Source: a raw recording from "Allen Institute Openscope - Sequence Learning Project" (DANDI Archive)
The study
Head-fixed mice on a running wheel passively watch three 2 s greyscale natural movie clips (A, B, C) while a multi-plane two-photon microscope images four visual cortical areas at two depths each. Random-order sessions come before and after training sessions with the fixed sequence A-B-C. The collection was made to ask whether cortical neurons come to predict a learned sequence, and whether this is common to several areas.

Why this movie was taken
It is one excerpt of many, not chosen for its content. Awake female mouse 677038 (103 days; Cux2-CreERT2;Camk2a-tTA;Ai93) expresses GCaMP6f in upper-layer excitatory neurons, brighter when a cell fires. Anteromedial visual cortex (AM), 254 µm deep; training session, repeats 15-25 of 500, one earlier training session. Left: fluorescence, fixed contrast. Right: dF/F against each pixel's median in the clip, 0% black to +32% white; flickering speckle is noise. 142 frames over 59.25 s (about 0.42 s apart), each averaging 4 raw frames, smoothed, motion-corrected by the authors; pixels 1.15 µm. Clips run back to back, with A from 0.8 s and about every 6 s. Mean running speed is about 20 cm/s in the first 3 s, 48-70 cm/s from 3 to 45 s, and 0-5 cm/s afterwards. Averaging hides fast events; constantly active cells may look dim at right.

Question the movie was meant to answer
Which cells change in fluorescence, when, and does this bear any relation to the clips or to running?

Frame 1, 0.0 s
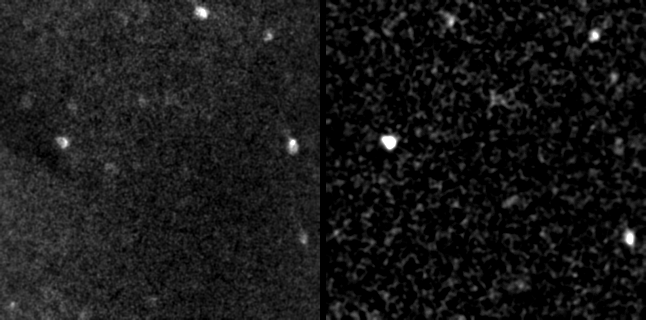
The tissue is upper-layer anteromedial visual cortex, where Cux2-lineage excitatory neurons carry GCaMP6f. Spikes open voltage-gated calcium channels, and calcium binding makes the sensor brighten within tens to hundreds of milliseconds and fade more slowly, so a bright soma reports recent firing rather than single spikes. In other recordings, higher visual areas such as AM combine visual drive with locomotion and arousal signals. The experiment asks whether these neurons come to predict the fixed A-B-C order; here, any clip-linked cell should recur about every 6 s, while a running-linked cell should follow wheel speed.

The network is sparsely active now, with clip C presumably ending and the mouse running moderately. Three somata stand clearly above their own medians: one toward the left beside a dark band, probably a vessel's shadow, saturates the dF/F scale, and two others, near the upper right corner and the lower right edge, are also raised. Two somata that are bright in raw fluorescence, at the top and the right edge, barely register in dF/F, so they are near their usual level, through sustained activity or high resting fluorescence. Most other labelled cells are dim, consistent with little firing. One frame cannot link any cell to clip or running.

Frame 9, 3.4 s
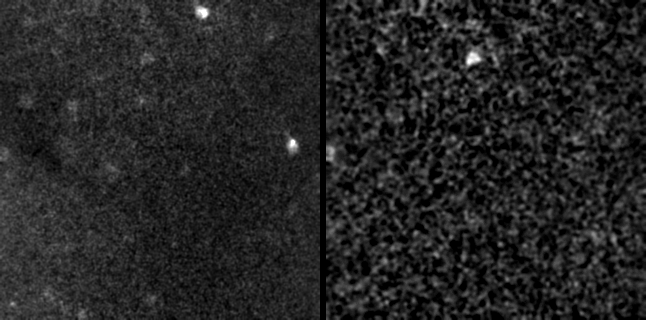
The three cells raised at the start have stopped firing, and their calcium has been cleared. The left soma fell from saturating the dF/F scale to a modest signal within 0.4 s and was gone by 0.8 s. The upper right soma followed a similar course, while the lower right one lingered faintly until 2.1 s. Such decay fits a brief burst ending near the close of clip C; if it is clip-locked, these cells should brighten again around 6 s.

Different cells are now active. A soma at upper centre, briefly faint at 2.1 s during clip A, now brightens clearly about 0.6 s into clip B, and one at the left edge has been raised since 2.5 s, late in A. Signal also lifts diffusely across the field, just after running accelerates. Arousal-driven neuropil activity could do this, but the lift is no smaller over the dark vessel than over bright tissue, which better suits stray light, perhaps from the monitor. The tissue stays in register to within 1 µm, so sideways displacement is a poor explanation. Clip B and running changed almost together, so neither can yet be credited. The two bright somata stay steady.

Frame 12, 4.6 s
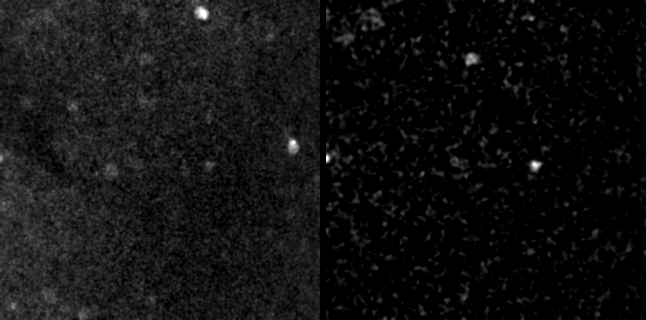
The upper-centre neuron fires strongly through the middle of clip B, then its signal falls before the clip ends. Its soma saturates the dF/F scale at 3.8 and 4.2 s and is weak by 4.6 s. At its peak a thin process beside it, probably a dendrite, also brightens, as if spikes carried calcium into it, though a small focus shift could have revealed it. A central soma right of the midline, barely raised at 4.2 s, becomes the clearest active cell as clip B closes, so activity is passing between single cells rather than rising together. Whether this order follows the movie needs the next clip B, from about 8.8 s.

The left-edge cell vanishes at 3.8 s and returns with a curved process at 4.2 s; it is cut by the border, so even a slight displacement could mimic part of this switching.

The diffuse lift collapses within 0.4 s although running is still fast on average. That weakens sustained running drive as its cause. The drop is shared by the vessel shadow and the tissue, and the image hardly moves, so a fall in monitor light or a brief neuropil event explains it better than displacement.

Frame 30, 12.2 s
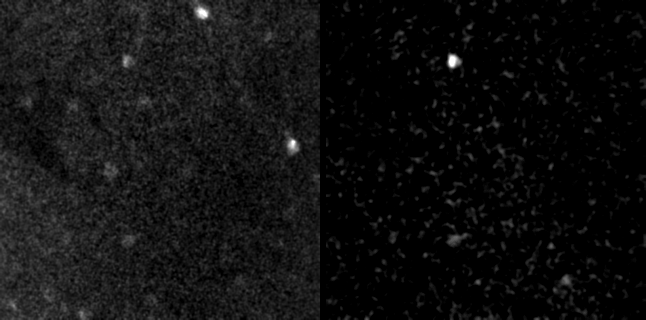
The network passes activity among a few cells, and the earlier responders do not repeat convincingly. A soma left of centre saturates from 5.5 to 6.7 s, through the middle and end of clip C, and at 5.9 s calcium fills an attached dendrite, probably carried by spikes propagating back from a strong burst. A neuron at the right border and one near the top border fire with it, a left-edge cell follows at 7.6 s, and a lower-left soma peaks at 8.4 s, late in A. The soma left of centre is silent at the equivalent moments of the next C. Instead, a soma to the left of the earlier upper-centre neuron, faint at 10.5 s, fires strongly.

The upper-centre neuron is absent at 9.7 s, when clip B reaches the phase that drove it before, and the right-border neuron, active in C, now fires in mid-B. This weakens strict clip-locking, though a variable visual response remains possible.

The diffuse lift appears early in both Cs (5.0 and 11.3 s), as A opens (7.1 s) and most strongly 0.9 s into B (9.7 s), and is gone late in A at 8.4 s. Running stays fast throughout, so the lift relates to the clips rather than to sustained running.

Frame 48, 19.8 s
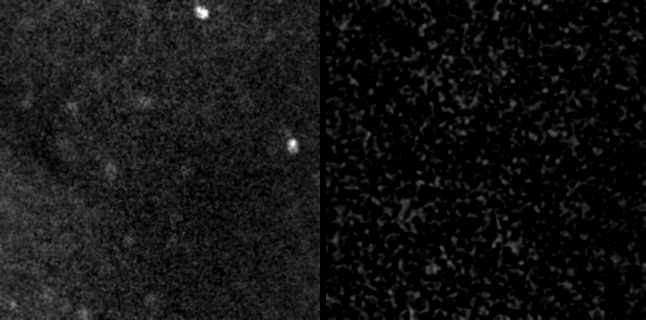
A few neurons now fire at similar phases in successive sequences, the first hint of a clip relation among somata. The upper soma left of upper centre stays bright into clip A at 13.4 s and is silent by 14.7 s. It is moderately active again at 18.5 s, late in clip C and about one sequence after its strong response at 12.2 s. A lower soma left of the midline, weak at 12.2 s, rises by 15.5 s in clip B, stays active through late C, and is quiet now. Two passes may still be coincidence.

A left-edge cell fires through mid and late B, saturating at 16.0 s, but it lies about 50 µm from the left-edge cell of the first B, so these are two neurons and not a repeated response. The upper-centre neuron again does not stand out.

The diffuse lift is strong from 15.5 to 16.0 s, returns early in C at 17.2 s and is gone by 18.5 s. It has now come early in all three clip Bs and all three full Cs, rising as much over the dark vessel as over tissue. Monitor light reaching the detector fits this well, though visually driven neuropil could add to it. Fast running continues, so the present quiet does not follow wheel speed.

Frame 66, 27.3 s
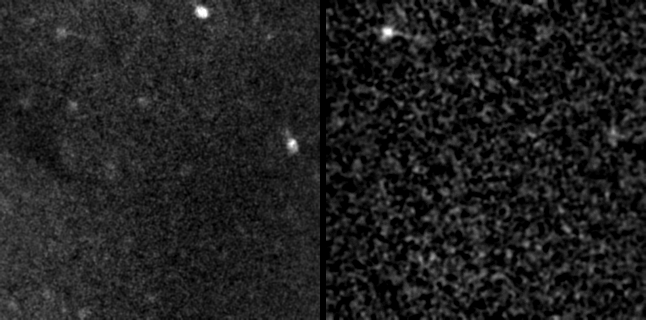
The network stays sparse, and its strongest events are brief bursts in single neurons. The soma left of centre, weakly raised from 22.7 s late in clip B, saturates about 0.6 s into clip C at 23.5 s, its dim middle fitting a sensor kept out of the nucleus, and is back near its median by 24.8 s. It is the cell that burst through the first C; around the two intervening B-to-C changes it rose only weakly, at 10.5 and 17.2 s, so any visual response is unreliable. A weaker upper-right soma brightens with it.

The central soma right of the midline is modestly raised at 20.6 and 25.2 s, near the end and the start of A. The lower soma left of the midline is modestly raised at 24.8 s, as C gives way to A.

Now, about 0.5 s into clip B, an upper-left neuron saturates and a faint process beside it brightens, probably a dendrite. It was also raised at this phase at 9.2 s, but not in the other Bs, and it has brightened outside B.

The diffuse lift is strong at 21.4 s, fades through B, returns weaker early in C, is almost gone late in A, and is strong again now. Running remains fast on average, so it does not explain this cycle.

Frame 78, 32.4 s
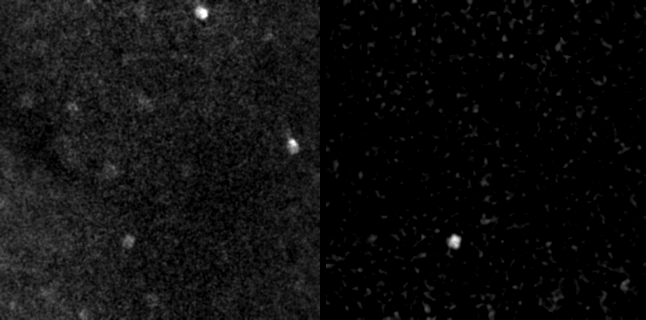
The population stays sparse, and one neuron now produces the interval's strongest burst. The lower soma left of the midline, the late-C cell followed earlier, is weakly raised from 29.8 s, about 1 s into clip C. It saturates by 31.1 s, only 0.2 s into A, and stays saturated to 31.9 s; at 31.5 s a short process beside it brightens, probably a dendrite filled with calcium by back-propagating spikes. By 32.4 s the soma is dimmer but still clear, as the sensor decays once firing has slowed.

Its late-C activity recurs, but the peak has slid into A, a phase where it was quiet at 19.8 s, so a clip preference is at best loose.

The upper-left neuron is silent by 28.2 s. Modest single-cell signals follow, in a lower-right soma at 29.0 s and an upper-right one from 30.7 to 31.1 s.

The diffuse lift does not simply fade: it falls by 28.6 s at the end of B, returns weaker at 29.0-29.8 s early in C, falls again, and flickers back at 31.1 s as A opens. The same order of peaks, largest in B, smaller in C and brief in A, appeared in earlier sequences, so it follows the clips; fast running again fails to explain it.

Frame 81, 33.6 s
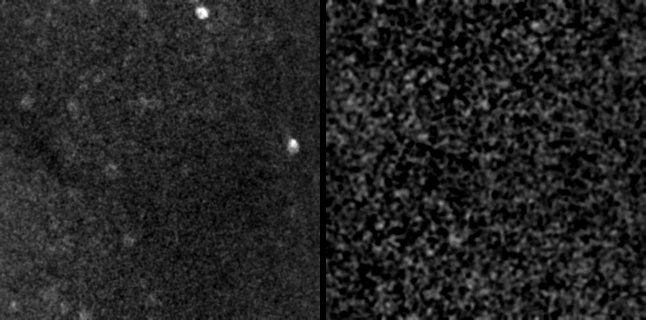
The lower soma left of the midline finishes its burst as clip A gives way to B. Its signal drops by 32.8 s, just before B begins, and barely exceeds its surroundings by 33.6 s, a decline over about a second that fits calcium clearance and sensor decay after firing has slowed or stopped. No other soma clearly takes over.

The main change is field-wide. The diffuse lift is almost absent at 32.8 s, clear by 33.2 s and stronger at 33.6 s, about 0.7 s into B. It has now been seen during all six clip Bs, which makes B its best-supported clip relation, although it also occurs early in C and as A opens. Fast running persists on average, so wheel speed does not explain this timing. Visually driven calcium in the many fine axons and dendrites of the neuropil could produce it. But the rise is as large in the dark vessel shadow, where there should be less labelled tissue, as in the bright tissue beside it. That favours monitor light reaching the detector and following B's brightness, added evenly across the field.

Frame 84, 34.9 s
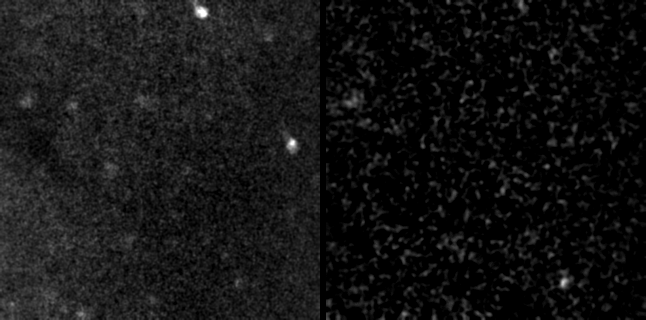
Two neurons fire together midway through clip B. About 1.2 s into B, a soma near the left edge goes from barely raised to bright within one 0.4 s step. Faint processes appear around it, and a long thin one curves away below, perhaps its dendrite. It fades over the next 0.8 s, as calcium is cleared and the sensor decays. A lower-right soma brightens at the same moment but stays raised as clip C approaches, suggesting firing lasted longer there. A soma left of centre rises weakly at 34.5 s, then fades.

The left soma lies well inside the border, about 70 µm or more from the two left-edge cells active in earlier Bs, so this is its first clear burst and no evidence yet of a B preference. The processes appear together with the rise of the soma, as calcium entering with spikes would, but they last only one frame, so a brief focus shift could contribute.

The diffuse lift declines through late B under fast running, so it follows only part of the clip.

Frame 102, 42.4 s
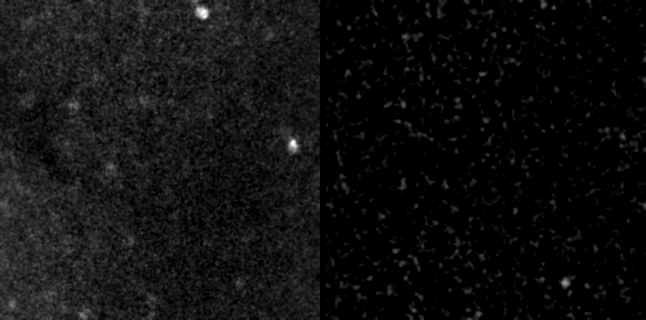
The left soma fires again, far more strongly, as clip C opens, and calcium lights up much of its dendritic tree. At 35.3 s, 0.4 s into C, the soma saturates while an arching branch above and a thin process reaching about 170 µm below brighten where faint ones appeared at 34.1 s. Spikes propagating into the dendrites would do this. The repeat in the same places favours real calcium entry, though a slight focus change could add to it. By 35.7 s the processes have dimmed while the soma is still saturated; the soma then fades through A.

A small group joins late in C at 36.1-36.6 s: the left-edge cell of 16.0 s and the lower soma left of the midline. A soma near the top fires late in A, and the central soma right of the midline, faint as A ends, is strong by mid-B. The lower-right soma, active from mid-B through C into early A, is strong again at 41.2 s, early in C. Having also been raised at 29.0 s, it has been active early in three successive Cs, a tentative clip candidate.

The diffuse lift is absent at 38.7 s, strong in the seventh B, weaker in early C and gone now, again following the clips rather than the steady fast running.

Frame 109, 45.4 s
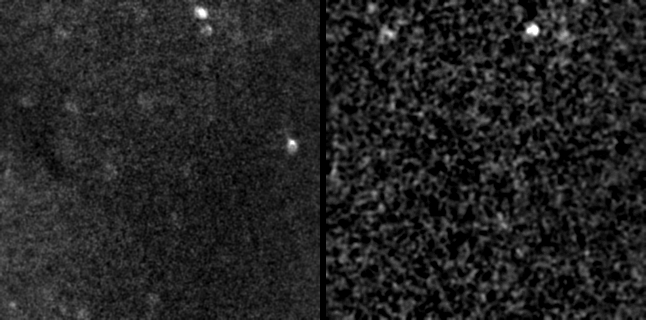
Single neurons still fire in turn through clip A, and then the signal rises across the whole field just as the mouse stops. About 0.5 s into A, a lower-left soma saturates. It is weaker at 43.7 s and quiet by 44.5 s, as expected after a brief burst. The soma near the top border then fires late in A and fades as B begins. It also brightened as the previous A ended, so it is a tentative late-A candidate, though it fired in mid-C at 5.9 s too.

At 45.4 s, 0.5 s into B, a soma below the steadily bright upper cell saturates, a fainter upper-left soma appears, and the diffuse lift returns strongly after being slight at 45.0 s. The upper-left soma is the one raised at this phase at 9.2 and 27.3 s, which makes it the best early-B candidate so far. Running ends at almost the same moment, and the two bright cells dip slightly as the image shifts by just under 1 µm. That small movement does not explain the lift, which is as large in the vessel shadow as in the tissue and repeats its earlier timing in B. Monitor light fits it best; the next B, with the mouse still, can test running further.

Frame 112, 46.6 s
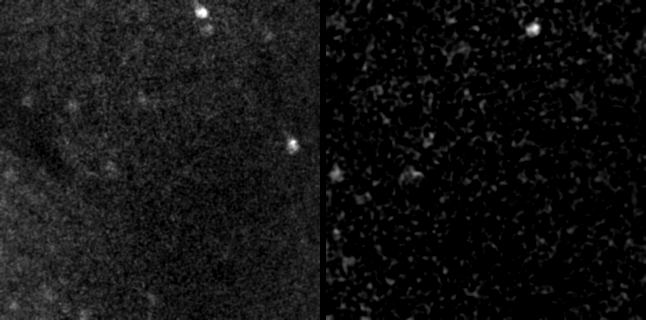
The network is still firing in brief, separate bursts now that the mouse has stopped running. A left-edge soma jumps from unremarkable to bright at 45.8 s, about 0.9 s into clip B, stays strong at 46.2 s and is weak by 46.6 s, as expected when calcium is cleared after a short burst. It lies fully inside the field, more than 20 µm from the two border cells seen in B at 4.2 and 16.0 s, so it is a third neuron there and not a returning B response. With the wheel nearly still, displacement is an unlikely explanation.

The soma below the steady upper cell stays raised for over a second, suggesting longer firing, whereas the upper-left soma is quiet by 45.8 s. A lower-right edge cell appears briefly at 46.2 s. Stopping has therefore not silenced the population.

The diffuse lift fades through late B, much as it did under fast running in the sixth B. This favours a clip-linked cause, with monitor light the likeliest, over any lasting effect of stopping.

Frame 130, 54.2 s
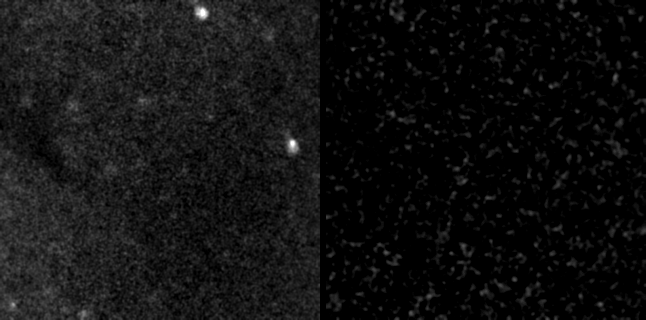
A small group of neurons fires together as clip C begins, and then the population falls quiet while the mouse is nearly still. The left-edge cell, weak at 46.6 s, saturates again about 0.6 s into C and is back near its median by 49.2 s. The soma below the steady upper cell is still bright with it, a soma near the top saturates at 47.5 s, and two cells at the right edge are raised. Since the left-edge cell fired in both B and C, and is silent in the next of each, it prefers neither reliably. A small soma at the lower border then fires in clip A, fading by 50.4 s, and no soma stands out after that. Because the group fired after running had ended, the later quiet is not a simple effect of stopping.

The diffuse lift is present in early C, slight in early A, nearly gone late in A, strong 0.8 s into the ninth B and back early in C. Seeing the same cycle without running makes wheel speed and running-related displacement poor explanations. It again rises as much over the vessel shadow as over tissue, with no matching soma responses at 51.7 s, which favours monitor light over neuropil calcium.

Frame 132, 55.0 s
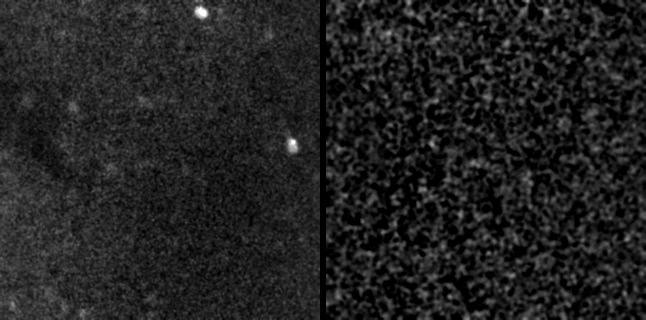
The neurons stay almost silent through the end of clip C, and then the signal rises across the whole field just as clip A begins. At 54.6 s a small upper-left soma and the steadily bright right-edge cell are only faintly raised. Neither stands out at 55.0 s, so they may reflect little firing or mere fluctuation.

The diffuse lift goes from almost nothing to clear within one 0.4 s step, about 0.2 s into A. A smaller lift has accompanied the opening of most earlier As, as at 7.1 s, so the signal follows the C-to-A change as well as clips B and C. With the mouse nearly still, running cannot explain it.

A cut to a new scene could drive many visual axons and dendrites at once. However, so abrupt a rise, equal in the vessel shadow and the surrounding tissue and with no matching soma response, better suits a change in monitor light reaching the detector. A passing arousal or focus shift would be less likely to recur at the same clip change.

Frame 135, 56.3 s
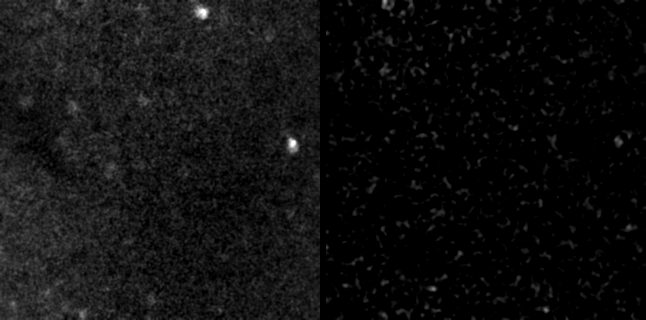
The field-wide signal fades during clip A, and one neuron at the top border gives a short response. The lift falls sharply by 55.5 s, lingers at 55.9 s and is almost gone by 56.3 s, 1.5 s into A. It was also present early and nearly absent late in the previous A, so this repeats within a clip while the mouse is almost still, and running is not needed for it. Calcium clearance and sensor decay in neuropil could produce the fall, but so could a drop in monitor light; most somata again do not follow it.

The top-border soma appears about 1.1 s into A and is already weaker in the next frame, its ring shape fitting sensor kept out of the nucleus. A brief burst is likely, though at the border a small tissue shift could contribute. A soma left of centre is only faintly raised at 55.5 s, and the right-edge cell fluctuates weakly, so firing remains sparse.

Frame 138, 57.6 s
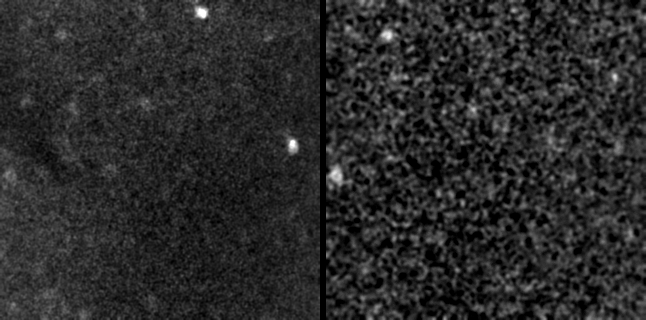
The neurons become active again as clip A gives way to B, with the mouse still almost stationary. An upper-left soma rises at 56.7 s, saturates at 57.1 s and is dimmer by 57.6 s, as expected when a brief burst ends and calcium is cleared. It is the cell seen early in B at 9.2, 27.3 and 45.4 s, which makes it the best single-cell clip candidate, though it skipped most other Bs. Its rise appears just before B, which could reflect late-A drive or anticipation, but 0.4 s averaging and one pass cannot decide.

A left-edge soma then brightens 0.7 s into B. It is the cell that fired in B and C soon after running stopped, so this is a second response in mid-B, but it was silent in the B between and through all those during running.

The diffuse lift builds over about a second and is now strong, so it has been seen in all ten Bs, running or not. The rise is shared by the vessel shadow and the tissue. It fits gradually rising monitor light better than a sudden displacement, and leaves little need for a neuropil response, though it does not exclude one.

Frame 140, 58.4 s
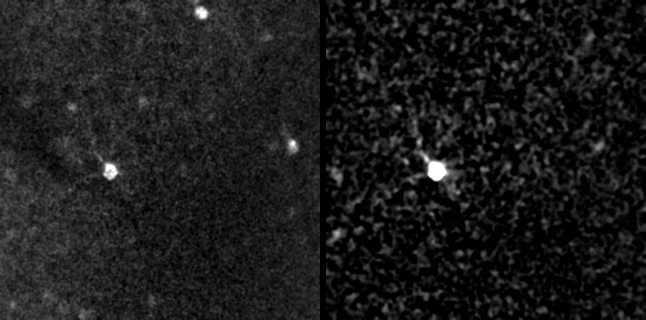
One upper-layer neuron fires the interval's strongest burst late in clip B, while the field-wide signal falls. The soma left of centre, hardly above its median at 58.0 s, saturates about 1.6 s into B. Calcium also fills a process running up from it and, more faintly, others around it, probably dendrites invaded by back-propagating spikes. The soma's own large brightening in raw fluorescence makes a focus shift an unlikely explanation.

This is the cell that burst in C from 5.5 s and again at 23.5 s, so its firing now precedes C. Anticipation is possible, but one pass cannot show it, and irregular firing fits equally well. The mouse is nearly still, so strong bursts do not require running.

The left-edge cell stays raised at 58.0 s and is weak by 58.4 s, as calcium clears. The diffuse lift fades through late B again, so it behaves separately from this neuron, as monitor light would.

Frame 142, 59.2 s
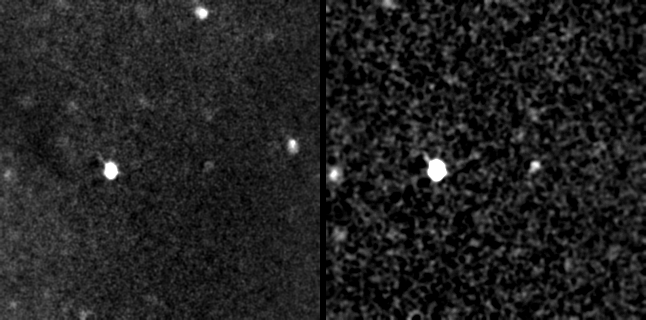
The neuron left of centre keeps up its burst as clip B gives way to C, even with the mouse almost still. Calcium spreads along several processes at 58.8 s, probably dendrites invaded by back-propagating spikes. By 59.2 s only a short stub remains clear, while the soma is still saturated. Thin dendrites probably clear calcium faster than a soma, though a slight focus shift could also hide them. Having also burst in C from 5.5 s and at 23.5 s, this cell loosely favours the passage from B to C, skipping most passes.

Two other cells join. The central soma right of the midline, faint at 58.8 s, is clear by 59.2 s; it also fired late in the first B, at 4.6 s, and in mid to late B around 39.9 s, but stayed silent in most Bs. The left-edge cell of the past two sequences brightens again, now in C, so it is not B-specific.

The diffuse lift nearly vanishes at 58.8 s and returns clearly 0.4 s into C, as it has early in the other Cs. Over the clip, it relates to the movies better than any soma does, and neither follows running closely.

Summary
Upper-layer excitatory neurons in AM report firing through GCaMP6f: spikes admit calcium, the sensor brightens, and it fades as calcium is cleared. The network stayed sparse, with brief bursts in one or a few cells at a time. Three cells were raised at 0.0 s, and others then took turns, such as the upper-centre cell at 3.8-4.2 s, the soma left of centre at 5.5-6.7 s and the lower soma left of the midline at 31.1-31.9 s. The most striking burst came at 35.3 s, when a left soma and much of its dendritic tree lit up together. Small groups sometimes coincided, as near 7 s, late in C at 36.1-36.6 s and at 47.1-47.9 s. At times, as at 19.8 s, almost none stood out.

Separately, a diffuse lift rose and fell with the clips. Running stopped near 45 s. Several cells fired in the next 3 s, a quiet spell followed, and the neuron left of centre then burst from 58.4 s and was still saturated at 59.2 s.

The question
The movie answers partly. It shows which cells changed and when. The best clip relation is the diffuse lift: it peaked 0.5-1 s into all ten Bs, was smaller early in C and brief as A opened, and this six-second cycle accounts for about 70% of its variance, running or still. It is probably not neural (see 2). No soma followed a clip reliably. The best candidate is an upper-left neuron, raised early in B at 9.2, 27.3, 45.4 and 57.1 s, more than chance alignment would give, but it skipped most other Bs and sometimes fired elsewhere. The lower-right cell was active early in C at 29.0, 35-36 and 41.2 s only. Activity at the left edge came from three neurons, none tied to one clip. The number of active somata did not follow wheel speed (19.8 s, running and quiet; 47.5 s, still and active); in other recordings running lowers as well as raises activity in higher visual areas [PMC8967903]. Ten sequences with one stop cannot exclude weak effects or test prediction.

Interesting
1. Strong bursts brightened thin processes (5.9, 31.5, 34.1, 35.3, 58.4-58.8 s), at 35.3 s over about 170 µm. Back-propagating spikes probably filled dendrites with calcium that cleared faster than in the soma. Fairly sure, since the same tree lit up in two bursts; focus shifts could contribute. In layer 5 cells, somatic bursts can likewise spread calcium far into dendrites [PMC6974354]. Test with faster imaging, a calcium-insensitive red marker and local sodium-channel block.

2. The diffuse lift is probably monitor light reaching the detector. It added about the same signal to a dark vessel shadow as to bright tissue. In another AM session of this mouse, still throughout and dimmer, nearly the same waveform and size recurred (correlation 0.98), and with random clip order each clip kept a similar time course; recordings from two other mice did not show it clearly. A neuropil contribution is not excluded. Epileptiform flashes, rarely reported in this genotype [PMC5604087], are much briefer and would not keep time with the clips. Test by recording with the laser blocked while the clips play, and by comparing the lift with clip brightness.

3. Two somata, at the top and the right edge, stayed bright throughout with little change. They may fire steadily, or contain excess sensor, perhaps filling the nucleus as in unhealthy cells. Low confidence. Test with high-resolution stacks, a nuclear marker and targeted electrical recording.

